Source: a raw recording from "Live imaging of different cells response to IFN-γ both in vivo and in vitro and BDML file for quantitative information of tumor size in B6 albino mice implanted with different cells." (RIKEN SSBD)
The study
Mouse tumour lines carry an interferon sensing probe. Here IFN-γ-responsive GAS elements drive an mCherry-Akaluc fusion; this movie records only its bioluminescence. Knockouts are in the implanted cells, not the hosts: Ifngr1 (IFN-γ receptor), Gnaq (Gq alpha subunit), or both.

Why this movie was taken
One of a series following cohorts on successive days, so movies of one cohort are not independent replicates. Anaesthetised B6 albino mice, 7 days after subcutaneous implantation of BrafV600E melanoma cells, lie in two rows. Upper: parental (left), Gnaq-/- (right). Lower: Ifngr1-/- (left), Gnaq-/- Ifngr1-/- (right). Sides are inferred, probably three positions each. Left panel: lit reference. Right: luminescence, black-red-yellow-white, square-root scale, baseline-subtracted, lightly smoothed, fixed contrast, not comparable between movies. 108 frames, 30 s apart, 0 to 53.7 min; frames 11-17 are black, filling a pause from 4.5 to 8.7 min. AkaLumine-HCl (100 µL, 5 mM, intraperitoneal) was probably injected in this pause; exact times per mouse are unknown. Light needs substrate, so change within the session mainly reflects its supply; brightness also depends on tumour size and depth. Nominally 500 µm per pixel, unverified.

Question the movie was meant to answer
Where and when does luminescence appear around substrate injection, and does it differ between positions carrying different tumour genotypes?

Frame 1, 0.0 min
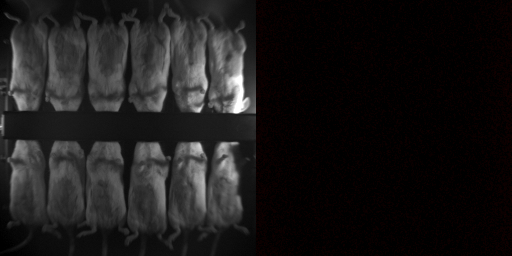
Twelve anaesthetised mice lie with their heads at the central bar, each carrying a week-old BrafV600E melanoma graft under the skin. The hosts have intact genes, so their immune cells, chiefly T and NK cells in other tumour models, can release IFN-γ into any graft. A tumour cell senses it through IFNGR1/IFNGR2; JAK1 and JAK2 then phosphorylate STAT1, whose dimers bind GAS elements and here drive mCherry-Akaluc. Akaluc oxidises AkaLumine using ATP and oxygen, emitting red to near-infrared light that crosses tissue well. The reporter thus accumulates over hours to days of signalling, while substrate delivery sets the light within minutes.

Ifngr1-/- cells should be deaf to IFN-γ, so light from them would reflect basal or IFN-γ-independent GAS activity. Gnaq loss tests whether Gq alters the response, and the double knockout tests whether any such effect needs the receptor.

Now the luminescence panel shows only faint background noise, with no focus at any mouse position in either row. That fits reporter cells awaiting substrate: without AkaLumine even abundant Akaluc is silent, so this darkness says nothing yet about IFN-γ signalling or genotype. It is the baseline against which light after injection can be judged.

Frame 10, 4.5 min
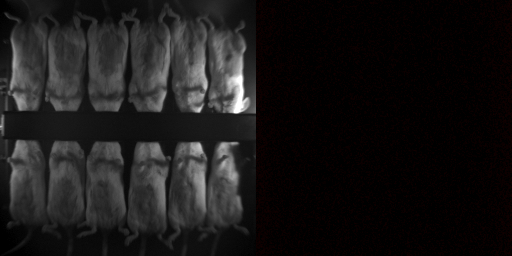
The grafts stay dark in all four genotype groups through the last frame before the pause, and the anaesthetised mice hold their posture. Reporter cells still appear to lack usable AkaLumine. Any Akaluc made over the past week therefore remains invisible, and nothing yet separates receptor-bearing from Ifngr1-/- tumours.

The flat record adds that no light builds up or fades over about four and a half minutes, as it might if substrate were already arriving or washing out. One qualification to the first note is that baseline subtraction could hide a weak, steady glow, such as residue from an earlier session's substrate, so this is evidence against change rather than proof of zero emission.

IFN-γ signalling may well be continuing in the grafts, but new Akaluc needs transcription and translation, so little would probably accumulate in this time. A rise within minutes after the pause would thus mostly report AkaLumine reaching enzyme that already exists.

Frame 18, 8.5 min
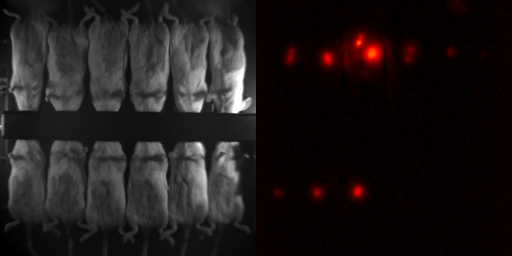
AkaLumine has now reached the grafts, and Akaluc made beforehand is oxidising it: foci appear in the rear trunk of several mice, which have also been repositioned, as expected after injection. A few minutes is probably too short for much new reporter synthesis, so this onset mainly reports delivery to existing enzyme.

All three parental positions glow. The third mouse is brightest, with a large focus and a smaller one nearer the tail; the second could be separate tumour tissue or signal from elsewhere, and the haze around them is probably scattered light. Gnaq-/- grafts are weaker, fading to barely detectable at the outermost position.

All three Ifngr1-/- positions also emit, so receptor loss does not silence the probe; basal promoter activity or other STAT1-activating cytokines could explain this. Double-knockout positions remain almost dark. Lower reporter content or smaller tumours could account for that, but so could later injection, so this early ranking is provisional.

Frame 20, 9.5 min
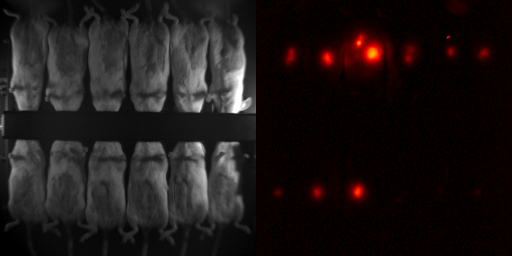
AkaLumine supply is rising in almost every graft, most steeply in the late-starting mice. The outermost Gnaq-/- graft climbs about 30-fold within a minute, from barely detectable to a clear focus close to its Gnaq-/- neighbours. So steep a rise is too quick for new reporter synthesis; substrate absorbed from the peritoneum has probably just arrived by blood and met stored Akaluc. Its earlier dimness therefore mainly reflected timing rather than weak GAS activity.

The double-knockout grafts are also beginning to emit, with very faint foci now at all three positions. The probe is present and active there, but whether these tumours hold little Akaluc or are only starting to receive substrate remains open.

The other grafts are filling too, though the square-root display makes it look modest. All three parental grafts and the innermost Gnaq-/- graft emit about 45% more than a minute ago, and the Ifngr1-/- grafts gain about 15, 30 and 90% from outermost to innermost. Relative gain is steepest toward the Gnaq-/- and double-knockout side, as expected if mice were injected one after another in that direction, so injection order may be mixed up with Gnaq genotype. The sharp point near the fifth Gnaq-row mouse's tail is far sharper than any graft and was absent 30 seconds earlier, so it is probably a detector hit, not tumour.

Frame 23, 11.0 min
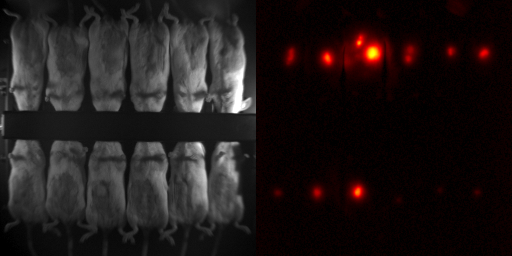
AkaLumine supply is still rising steeply in nearly all grafts, at different stages of filling. The brightest parental tumour's main focus gains almost half again over these 90 seconds, while the smaller focus nearer its tail gains only about a tenth. Both share one circulation, so the difference probably lies in local perfusion, substrate uptake or how close the enzyme is to saturation. The faint glow on the facing flank of the neighbouring Gnaq-/- mouse is probably spilled light from this tumour, not reporter activity there.

The outermost Gnaq-/- graft more than triples and now outshines the other two, which themselves gain about three-quarters. The other two parental grafts rise by about 20 and 40%. Among Ifngr1-/- grafts the innermost gains about 40% and the middle one about 16%, whereas the outermost and weakest is nearly flat, so its supply is probably furthest along.

All three double-knockout foci at least double but remain very dim. Since they are still climbing fast, delayed supply remains a partial explanation, alongside slower absorption, smaller tumours or less Akaluc. Their eventual level cannot yet be judged. The sharp point was gone by the next frame, supporting a detector hit.

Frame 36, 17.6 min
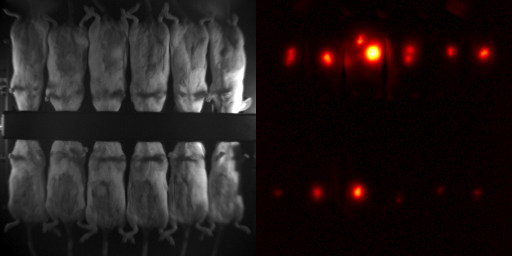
AkaLumine is still filling most grafts, and no general plateau has been reached. The brightest parental tumour's main focus gains about 80% over these six and a half minutes and its centre approaches the top of the display range, whereas the smaller focus nearer the tail dims slightly. Blood levels of substrate alone cannot explain opposite trends within one mouse. Probably the large mass takes up AkaLumine slowly through poorly perfused tissue, while the small one equilibrated early and is now losing substrate. Its dimming also argues against the smaller focus being mere spill from the main one.

All three Gnaq-/- grafts roughly double, including the late-starting outermost one, and the other parental grafts rise by about a third and three-quarters. The two brighter Ifngr1-/- grafts gain about 20 to 25%, while the outermost and weakest fades a little.

Double-knockout grafts also gain, two- to threefold, about nine minutes after the pause, so part of their initial darkness was late supply. Yet each still emits at least about tenfold less than any parental or Gnaq-/- graft, many of which are rising on a similar course. Delay alone explains so large a gap poorly, leaving less Akaluc, smaller tumours or poor delivery. The strong Ifngr1-/- emitter shows that receptor loss by itself need not produce such weak light.

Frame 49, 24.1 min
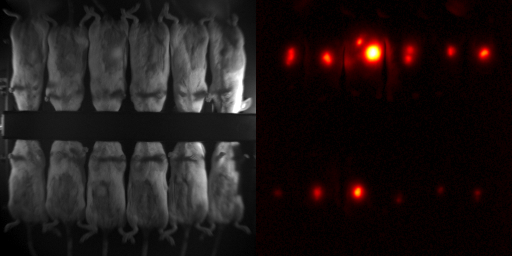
AkaLumine delivery and loss are approaching balance in many grafts, but tumours pass this point at different times. Over six and a half minutes all three Gnaq-/- grafts and the main parental mass gain only about 12 to 15%, whereas the outermost parental graft still gains about half. The middle parental graft has already turned and fades by over a tenth, and the weakest Ifngr1-/- graft by about a fifth. Such staggered crests probably reflect injection order, perfusion and local uptake. The innermost Gnaq-/- graft keeps two adjoining bright lobes, so its reporter-bearing tissue or blood supply is probably uneven.

The main parental mass now has its centre at the top of the display range, where further increase could be hidden. Its smaller focus nearer the tail dims by another tenth or so, which supports separate local substrate kinetics.

The double-knockout grafts still rise a little, by roughly 10 to 40%, consistent with late filling, but remain far below the receptor-bearing grafts. Yet the outermost Ifngr1-/- graft is about as dim as they are, while its two neighbours are much brighter. Variation within that one genotype is therefore large, and weak light alone cannot yet be assigned to the added loss of Gnaq.

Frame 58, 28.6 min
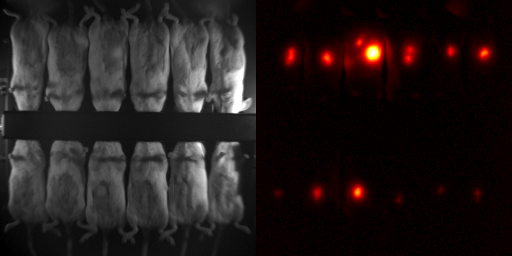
Substrate supply and use are close to balance in most grafts, which are near their crest. Over four and a half minutes the Gnaq-/- and Ifngr1-/- tumours change by no more than about 5%. The outermost parental graft still gains over a tenth, while the middle one loses about a tenth and is now no brighter than the outermost Gnaq-/- graft. Tumour cells evidently still have enough AkaLumine, ATP and oxygen to keep Akaluc working about 20 minutes after the pause, with no sign of a general failure of perfusion under anaesthesia.

In the brightest parental tumour, the main mass has stopped gaining; its centre is clipped by the display, but its unclipped rim has levelled off too. The smaller focus nearer the tail dims by about a fifth, consistent with local loss of substrate.

The double-knockout grafts now diverge: the innermost still gains slightly, the outermost holds and the middle one fades. All remain weak, so their low output probably reflects little Akaluc, small tumours or poor delivery more than late injection. The crest cannot separate these, nor show whether IFN-γ signalling is active now.

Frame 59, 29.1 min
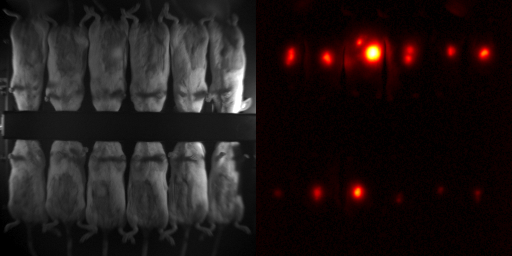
The grafts did not visibly change over these 30 seconds: every tumour keeps its brightness within frame-to-frame variation, including the two-lobed Gnaq-/- graft and the smaller focus in the brightest parental mouse. Near the crest, Akaluc in the tumour cells is still oxidising AkaLumine about as fast as circulation and local uptake replace it. The mice also hold their posture, so neither movement nor altered tumour depth is disturbing the comparison.

This steadiness is what slow kinetics predict: the dimming of the smaller parental focus and the middle double-knockout graft, and the continued gain of the outermost parental graft, run over minutes and are too gradual to see in one step. Half a minute is also too short for changed GAS activity to alter the Akaluc pool appreciably, so this stability says nothing new about IFN-γ signalling or genotype.

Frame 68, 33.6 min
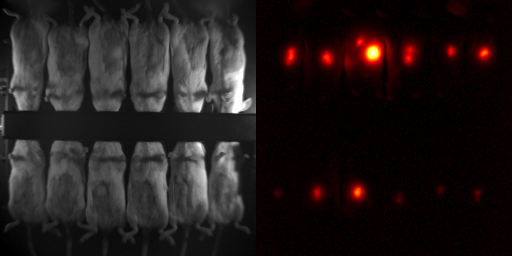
AkaLumine loss now begins to exceed supply in many grafts. Over four and a half minutes the main parental mass and all three Ifngr1-/- grafts lose about 10 to 14%, and the middle parental graft about 16%. The outermost parental graft still gains over a tenth and now overtakes its middle neighbour, so brightness order is not fixed. The Gnaq-/- grafts hold within about 4%, the double knockouts change little, and the smaller parental focus shows no clear further loss here.

In other work AkaLumine saturates luciferase at low concentrations and has a serum half-life of about 40 minutes after intraperitoneal injection (PMC4911627), and Akaluc-expressing cells reach maximal output near 20 µM (PMC8803776). Enzyme near saturation should give steady light even as blood substrate falls. The Gnaq-/- grafts still fit that, but the falling grafts do not: their Akaluc is probably below saturation and following the substrate, or limited by oxygen, ATP or temperature under anaesthesia. Because each graft peaks at its own time, ranking at one moment is a poor measure of stored reporter. The genotype comparison is otherwise unchanged.

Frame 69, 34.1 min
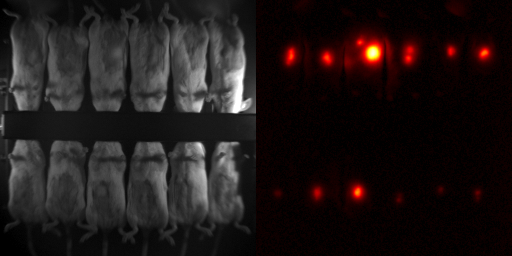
The grafts did not visibly change over these 30 seconds. Parental, Gnaq-/- and Ifngr1-/- tumours keep their brightness within frame-to-frame variation, the double-knockout foci stay faint, and the smaller focus in the brightest parental mouse shows no clear loss. Akaluc in the tumour cells is still working about 25 minutes after the pause; the slow decline that began in many grafts is too gradual to appear in one step.

The hosts' bodies show the only local difference: skin folds and fur over the trunk shift in the first and last mice of the parental and Gnaq-/- row and in the fifth and sixth mice of the other row, all double-knockout carriers, while heads and limbs mostly stay put. This is probably breathing caught at different phases under anaesthesia. The tumour foci in these mice do not shift with it, so respiratory movement is unlikely to explain the differences between grafts. The genotype comparison is unchanged.

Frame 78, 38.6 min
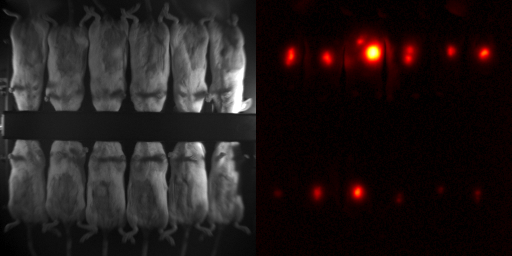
AkaLumine loss slightly exceeds supply in most grafts about 30 minutes after the pause. Over these four and a half minutes the main parental mass loses about 5%, the Gnaq-/- grafts about 3 to 7%, and the Ifngr1-/- grafts about 3 to 14%, with the brightest falling most. The outermost parental graft has reached its crest, and the innermost Gnaq-/- graft keeps both lobes. The main parental mass has therefore passed its filling phase.

The smaller parental focus loses about a fifth and the middle double-knockout graft about a sixth, while the other two double knockouts hold within their variation. A slow fall in blood AkaLumine should eventually dim all grafts together, and that shared decline is now emerging, although the square-root display halves the apparent size of small changes and makes the light look steady. Cooling or reduced oxygen under anaesthesia could add to it. The unequal rates suggest that local perfusion, uptake or enzyme saturation also differs between tumours. The genotype comparison is unchanged.

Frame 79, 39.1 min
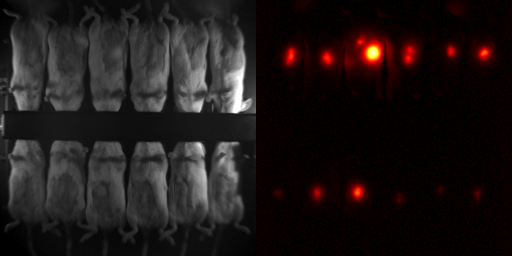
The grafts did not visibly change over these 30 seconds: Akaluc in the parental, Gnaq-/- and Ifngr1-/- tumours emits at the same level within frame-to-frame variation, and the double-knockout foci stay faint. The gradual decline over the preceding minutes, including that of the smaller focus in the brightest parental mouse, is too slow to see in one step. About 30 minutes after the pause, tumour cells still have enough AkaLumine, ATP and oxygen for strong light.

In the hosts, skin folds shift slightly over the trunk of a few mice in both rows, most clearly the fourth of each, while heads and limbs stay put. This again looks like breathing caught at different phases, and suggests the animals remain alive and anaesthetised. The foci do not move with it. So short a step adds nothing to the genotype comparison.

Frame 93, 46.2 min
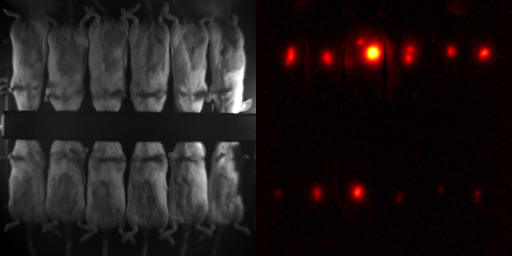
AkaLumine is now being lost from most grafts faster than it arrives. Over these seven minutes the main parental mass dims by about 9% and its smaller focus by about a fifth; the other parental grafts lose about 10 and 20%, the two brighter Ifngr1-/- grafts about 15%, and the outermost Gnaq-/- graft about 10%. Since grafts in both rows and in several genotypes fall, a shared cause such as falling blood substrate is likely, so Akaluc in these tumours is probably not saturated. Reduced oxygen, ATP or body temperature under long anaesthesia could also slow the reaction. The other two Gnaq-/- grafts lose only 2 to 4%, so their enzyme may be nearer saturation or their tissue may retain substrate longer.

The double-knockout foci stay faint. The outermost now looks split along the body axis because its brighter part, toward the head, is fading while a weaker part toward the tail holds. The innermost also has a second weak part, on its head side. These are probably uneven reporter-bearing tissue or perfusion in small tumours. None of this changes the genotype comparison.

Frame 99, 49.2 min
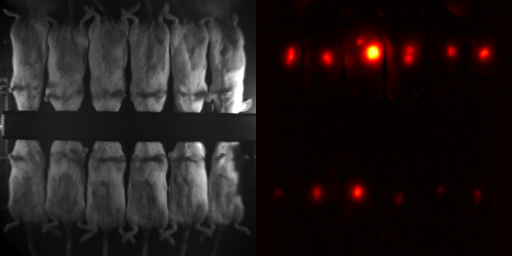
Most grafts keep dimming slowly about 40 minutes after the pause, at a rate hard to see over these three minutes. The Ifngr1-/- grafts lose about 7 to 8%, the main parental mass about 4% and the Gnaq-/- grafts about 2 to 7%, while the weak double-knockout foci persist. Akaluc is therefore still oxidising AkaLumine, but with a gently falling supply, or with cooling or less oxygen under anaesthesia. The change is common to both rows and several genotypes, which favours such a shared cause over altered GAS activity in any one tumour.

The outermost double-knockout graft keeps its two faint parts in the same places, and the innermost one also has two. Both positions showed paired foci in the recording of this cohort a day earlier, so the unevenness probably belongs to the grafts; separate nodules, uneven reporter content, perfusion or overlying tissue could produce it. The genotype comparison is unchanged.

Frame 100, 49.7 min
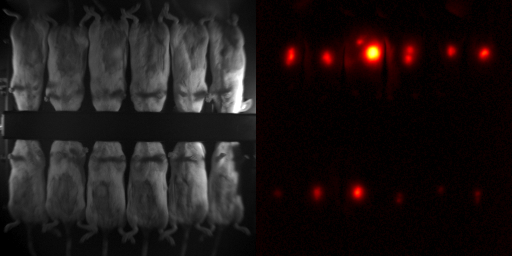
The grafts did not visibly change over these 30 seconds. Akaluc in the parental, Gnaq-/- and Ifngr1-/- tumours keeps oxidising AkaLumine about 41 minutes after the pause, and the double-knockout foci stay faint. The main parental mass and its smaller focus nearer the tail both hold within frame-to-frame variation; their slow loss of substrate does not show in one step.

The outermost double-knockout graft keeps its two faint parts in the same places, consistent with real unevenness in reporter content, perfusion or overlying tissue.

The hosts keep their posture. The brightest parental mouse shows the clearest movement, a shift of skin and fur over the trunk that is probably a breath, yet its foci stay in place and at the same strength, so breathing hardly affects the measured light. Half a minute is too short to alter the Akaluc pool appreciably, so the genotype comparison is unchanged.

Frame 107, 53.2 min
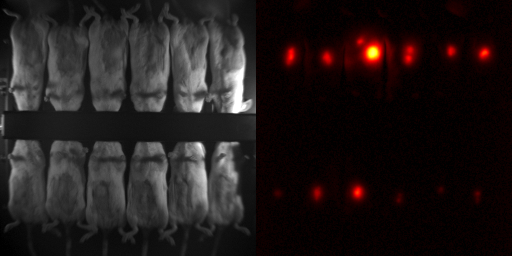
The grafts continue a slow, uneven decline about 44 minutes after the pause, with Akaluc still oxidising AkaLumine in tumours of all four genotypes. Over these three and a half minutes the main parental mass loses about 9% and the middle parental graft about a fifth, while Gnaq-/- and Ifngr1-/- grafts change by no more than about 6%. Since 33.6 min the main mass has fallen with a half-time of roughly 43 minutes, near the serum half-life of about 40 minutes reported for intraperitoneal AkaLumine (PMC4911627), so falling substrate is a sufficient explanation. Its smaller focus shows no clear further loss, and the faint outermost double-knockout graft keeps its elongated shape.

Brightness order has shifted as grafts crested and faded at different rates; the middle parental tumour, once second in its row, is now well below several neighbours. The large gaps nevertheless persist: all parental and Gnaq-/- grafts emit clearly, Ifngr1-/- grafts range from bright to very dim, and double knockouts are uniformly weak. Less GAS-driven reporter where the receptor is missing could contribute, but the bright Ifngr1-/- graft shows receptor-independent output. With about three mice per genotype and unknown tumour size and depth, an added effect of Gnaq loss remains a guess.

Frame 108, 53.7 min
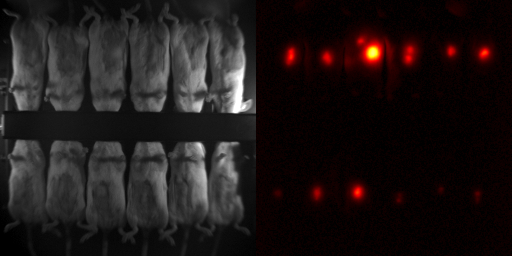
The grafts did not visibly change over these last 30 seconds: Akaluc in all four genotypes is still oxidising AkaLumine about 45 minutes after the pause. The recording ends during a decline shared by most grafts: compared with its own crest, the main parental mass has lost about a third, the brightest Ifngr1-/- graft about half and the middle parental graft nearly two-thirds, whereas two Gnaq-/- grafts have lost less than a fifth. Such unequal losses probably reflect local perfusion, substrate retention and enzyme saturation. The hosts keep their posture; the uniform change in shading is lighting, not breathing.

One Ifngr1-/- graft now equals the outermost parental and two Gnaq-/- grafts, one is roughly half as bright as the weaker receptor-bearing grafts, and one is as dim as the double knockouts. Receptor loss alone is therefore not clearly separated from intact signalling here; basal GAS activity or other STAT1-activating cytokines could sustain the probe. The more consistent contrast is the weak double-knockout group, but less stored Akaluc, smaller or deeper tumours and differences between cell lines all remain possible.

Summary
IFN-γ released by host immune cells should act through tumour IFNGR and JAK1/2, letting STAT1 drive GAS-controlled mCherry-Akaluc. Akaluc needs AkaLumine, ATP and oxygen to emit. The movie tests stored enzyme more than ongoing signalling.

From 0 to 4.5 min every graft was dark. By 8.5 min, around the end of the pause, parental, Ifngr1-/- and most Gnaq-/- grafts emitted; the outermost Gnaq-/- graft rose about 30-fold by 9.5 min. That is too fast for new synthesis, so substrate had probably reached pre-existing Akaluc. Faint double-knockout foci were clear at all three positions by 9.5 min. Early relative gain was steepest toward the Gnaq-/- and double-knockout side, as expected from injection in that order.

Most grafts kept filling to about 18 to 32 min, then faded, though the square-root display makes this look like a plateau. The weakest Ifngr1-/- graft crested by about 14 min, the outermost parental near 37 min. The main parental mass crested near 24 min and lost about a third by 53.7 min; the brightest Ifngr1-/- graft lost about half. Falling blood substrate is a likely shared cause (reported serum half-life about 40 minutes, PMC4911627), but cooling or less oxygen under anaesthesia is possible. Gnaq-/- grafts declined less, perhaps through near-saturated enzyme or substrate retention.

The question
The movie answers partly. Timing and location are clear: no foci at 0.0 or 4.5 min, then discrete foci over the rear trunk at 8.5 min and at all twelve positions by 9.5 min. The pause hides the exact onset and its lag after each injection.

Large differences between positions persist (17.6, 33.6, 53.7 min), although closer ranks change as grafts crest at different times. Parental and Gnaq-/- grafts all emit clearly, Ifngr1-/- grafts range from bright to very dim, and all double-knockout grafts are weak. Parental and Gnaq-/- grafts overlap apart from one very bright parental tumour. A genotype cause is unproven: there are about three mice per inferred group, injection order may follow position, tumour size and depth are unknown, and no signal is normalised to tumour cells.

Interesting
1. One Ifngr1-/- graft glows as strongly as several receptor-bearing grafts, and in the July day 7 recording all three Ifngr1-/- positions are bright, while double knockouts are weak in both. Type I interferon, which also activates STAT1 dimers (PMC5985295), or basal promoter activity could drive the probe, and Gq might support it. The light is certain; the cause is a guess. Normalise Akaluc to a constitutive reporter and tumour mass, block IFNAR1 or JAK, and restore Gnaq.

2. In the brightest parental mouse, the main mass gains while the focus nearer the tail fades (11.0 to 24.1 min); afterwards both fade, the smaller one faster. Local perfusion and substrate uptake probably differ, or the smaller focus is not tumour: no matching tail-side focus is seen at this position a day earlier. I am confident of the opposite early trends but unsure of the cause. Perfusion imaging, a constitutive luciferase control and excised-tissue mCherry would test this.

3. The innermost Gnaq-/- graft has two lasting lobes, and the innermost and outermost double-knockout grafts each have two faint parts (46.2 min); all three pairs also appear on day 6. Reporter-bearing tissue, IFN-γ exposure or perfusion could be patchy. I am fairly sure of the lobes, not of their cause. Map mCherry, phosphorylated STAT1, T cells and vessels in sections.

